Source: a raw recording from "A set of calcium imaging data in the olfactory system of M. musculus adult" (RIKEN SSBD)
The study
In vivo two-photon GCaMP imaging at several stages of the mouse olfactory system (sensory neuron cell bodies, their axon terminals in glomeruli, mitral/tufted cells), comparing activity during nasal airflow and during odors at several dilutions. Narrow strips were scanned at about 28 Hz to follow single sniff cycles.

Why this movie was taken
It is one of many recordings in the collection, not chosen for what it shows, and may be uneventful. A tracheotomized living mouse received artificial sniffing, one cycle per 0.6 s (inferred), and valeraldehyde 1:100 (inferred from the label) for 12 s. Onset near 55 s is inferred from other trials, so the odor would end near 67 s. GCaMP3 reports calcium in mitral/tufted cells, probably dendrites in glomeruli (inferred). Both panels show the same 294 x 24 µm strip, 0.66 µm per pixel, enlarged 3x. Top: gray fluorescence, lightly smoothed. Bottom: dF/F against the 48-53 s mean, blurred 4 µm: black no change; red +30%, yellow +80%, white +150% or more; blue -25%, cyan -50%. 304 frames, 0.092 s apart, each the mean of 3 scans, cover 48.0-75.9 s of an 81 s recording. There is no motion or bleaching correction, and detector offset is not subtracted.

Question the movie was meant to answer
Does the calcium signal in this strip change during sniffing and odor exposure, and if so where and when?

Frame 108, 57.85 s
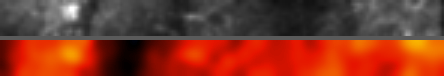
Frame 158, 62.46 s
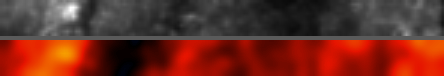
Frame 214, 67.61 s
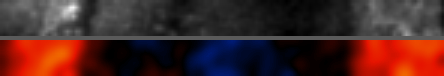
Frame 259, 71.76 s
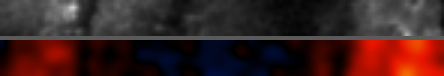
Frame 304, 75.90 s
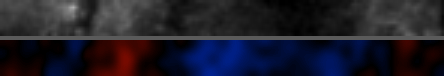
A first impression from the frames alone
Far neuropil steps up when odor leaves. During late odor the far neuropil sinks to peaks below 20%. As the middle neuropil's bursts fail, it recovers within one or two sniffs and then swings up to 40-48% for several seconds. Its sniff swing stays near its pre-odor size, so mostly the floor rises. The step is sharply bounded (67.61 and 68.72 s) and the notes find it in all four trials. An off-response riding on unchanged airflow modulation suggests release from tonic suppression or rebound. Odor dropping through the concentration range that best drives this glomerulus would look the same.

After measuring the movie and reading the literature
Smell patch brightens again when odor stops
In a living mouse, one patch of the brain's first smell relay fades during a 12-second odor and then brightens again within a breath or two of the odor ending, in all four repeats, while a nearby patch simply falls dark; why this happens was not tested.

The tests that would settle the cause - a blank valve switch, other dilutions, an odor concentration trace, sensory-terminal imaging and inhibition blockers - were not available. What follows separates what is seen from what is inferred.

Seen. The strip crosses several zones of mitral/tufted neuropil, probably glomeruli (inferred). The far-right zone steps up after valeraldehyde ends in 4 of 4 trials, by 20, 17, 15 and 12 points, whereas pre-odor contrasts of the same length never exceed 7. In the main movie it goes from 13% at 65.7 s to 29% at 69.0 s and is still 24% at 74 s. The whole zone takes part, with a fixed border, and the middle zone falls at the same time in 4 of 4. Averaging, blur, baseline choice or drift could not make opposite changes in adjacent zones.

The zone had responded strongly at odor onset and then faded, so this is a return. In 3 of 4 trials its sniff mean was still above baseline before offset. A second zone collapses fastest, and comes back only 3-8 s after offset, in 3 of 4 trials. The far-left zone merely regains its late-odor level after a brief dip.

The first reader's 'unchanged airflow modulation' is half right. Sniff amplitude is near its pre-odor size in 3 of 4 trials, but it had shrunk during odor and grew back in those three. Timing relative to the middle zone changes clearly in 3 of 4. On an assumed clock every zone except the poorly readable second zone in trial 1 advances, including the middle zone that does not return, and there is no consistent change relative to far-left. Timing therefore does not prove that odor lingers.

Inferred. I favour, at about 50%, attenuation of sensory input by sustained strong odor and recovery as odor clears. The nearest paper I opened, PMC11633753, reports a sensitive mouse glomerulus that drops below baseline under strong odor and rebounds after it ends, traced to sensory neurons. Against that match, the right zone mostly stays above baseline, the second zone goes below in only 2 of 4, and the middle zone fades faster than the right without returning. Release from inhibition in the bulb is a serious rival at about 33%: in trials 1 and 2 the zone rises directly as the middle fails, although in trials 3 and 4 it first sinks further. Glomerular OFF responses lasting seconds are published, with sensory inhibition argued unlikely to be the sole cause (PMC13066794). A flow change at the valve, about 10%, is not excluded without a blank.

The source paper could not be opened; the record is silent. All trials are one strip, presumably one animal. What remains new is the side-by-side, sniff-resolved course of neighbouring zones for one odor: a new case of a known kind, not a new phenomenon. Stronger and weaker valeraldehyde would decide: block predicts a later return after stronger odor and no fading for weak odor.

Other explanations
- Release from inhibition within the bulb (lateral or tonic), or rebound, about 33%. For: rises as the middle zone fails; in 2 of 4 trials (1, 2) the sniff mean rises with no prior fall; PMC13066794 sees glomerular OFF responses and argues sensory inhibition is unlikely the sole cause. Against: in 2 of 4 (3, 4) the right zone first sinks further while the middle fails; the second zone returns seconds late. Inhibition could cap a response that stays above baseline, and could be slow. Not tested.
- Airflow, pressure or sniff-clock change at the valve, about 10%. For: sniff transients are blunted in several zones near 67.2 s, and a timing advance is common to all zones. Against: seconds of elevation confined to some zones, while the middle zone stays near or below zero in trials 2-4. No blank trial.
- Off-response on unchanged airflow modulation (first reader), about 5%. Amplitude is near pre-odor in 3 of 4, but it fell during odor and regained, and timing relative to the middle zone changed in 3 of 4. A fixed-timing simulation with the real slow trend gives 0-1 degree of spurious shift after offset.
- Drift, focus or processing, about 2%. Displacement at most about 1.5 px without a jump at offset; no identical frames; fixed border.

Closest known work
- Nearest: PMC11633753 (passages opened; Sci Adv 2024). Same: mouse M/T glomeruli; under strong odor the most sensitive glomerulus responds transiently, falls below baseline, and rebounds after odor ends, later for stronger odor; feedforward and presynaptic inhibition tested and rejected as the cause, sensory depolarizing block inferred. Differs: ethyl tiglate and hexyl acetate; concentration varied; its glomerulus drops below baseline, which the right zone does not in 3 of 4 trials and the second zone does in only 2 of 4; its glomerulus is no longer first at high concentration. Left as new here: valeraldehyde, sniff-resolved course under artificial sniffing, neighbouring zones side by side.
- PMC13066794 (passages; iScience 2026). M/T glomerular OFF responses of seconds, in largely different glomeruli from ON; differs in 5 s odors, and here the same zone has ON and OFF rises.
- PMC11908152 (passages). Non-monotonic M/T glomeruli explained by bulb inhibition; concentration series.
- PMC3578271 (passages). OFF responses in juxtaglomerular neurons.
- PMC6397952 (passages). M/T cells signalling concentration decrements.
- PMC4585128 (opened, a check, no match for offset terms; abstract: habituation reflects reduced peripheral input).
- PMC8369031 (passages). Adaptation review; none of this in the passages.

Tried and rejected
Could processing have produced it? Averaging 3 scans, the 4 um blur (which only softens the border), the fixed 48-53 s baseline and the gray gamma could not make a rise in one zone and a fall in the next at one moment; gray and colour agree. The excerpt ends at 75.9 s, so the second zone's course is cut off. Uncorrected drift is small and does not step. No identical frames. Regions were drawn by me from visible brightness borders; equating zones with glomeruli is inferred.

Withdrawn after checking: second zone reliably earliest; far-left as a rebound above late odor; phase advance as evidence specific to residual odor.

Unexplained: right-zone odor response shrinks and baseline fluorescence rises from trial 1 to 4, the second zone returns earlier in later trials, and all zones advance in timing during odor (except the second zone in trial 1, whose pre-odor swing is too small to read).

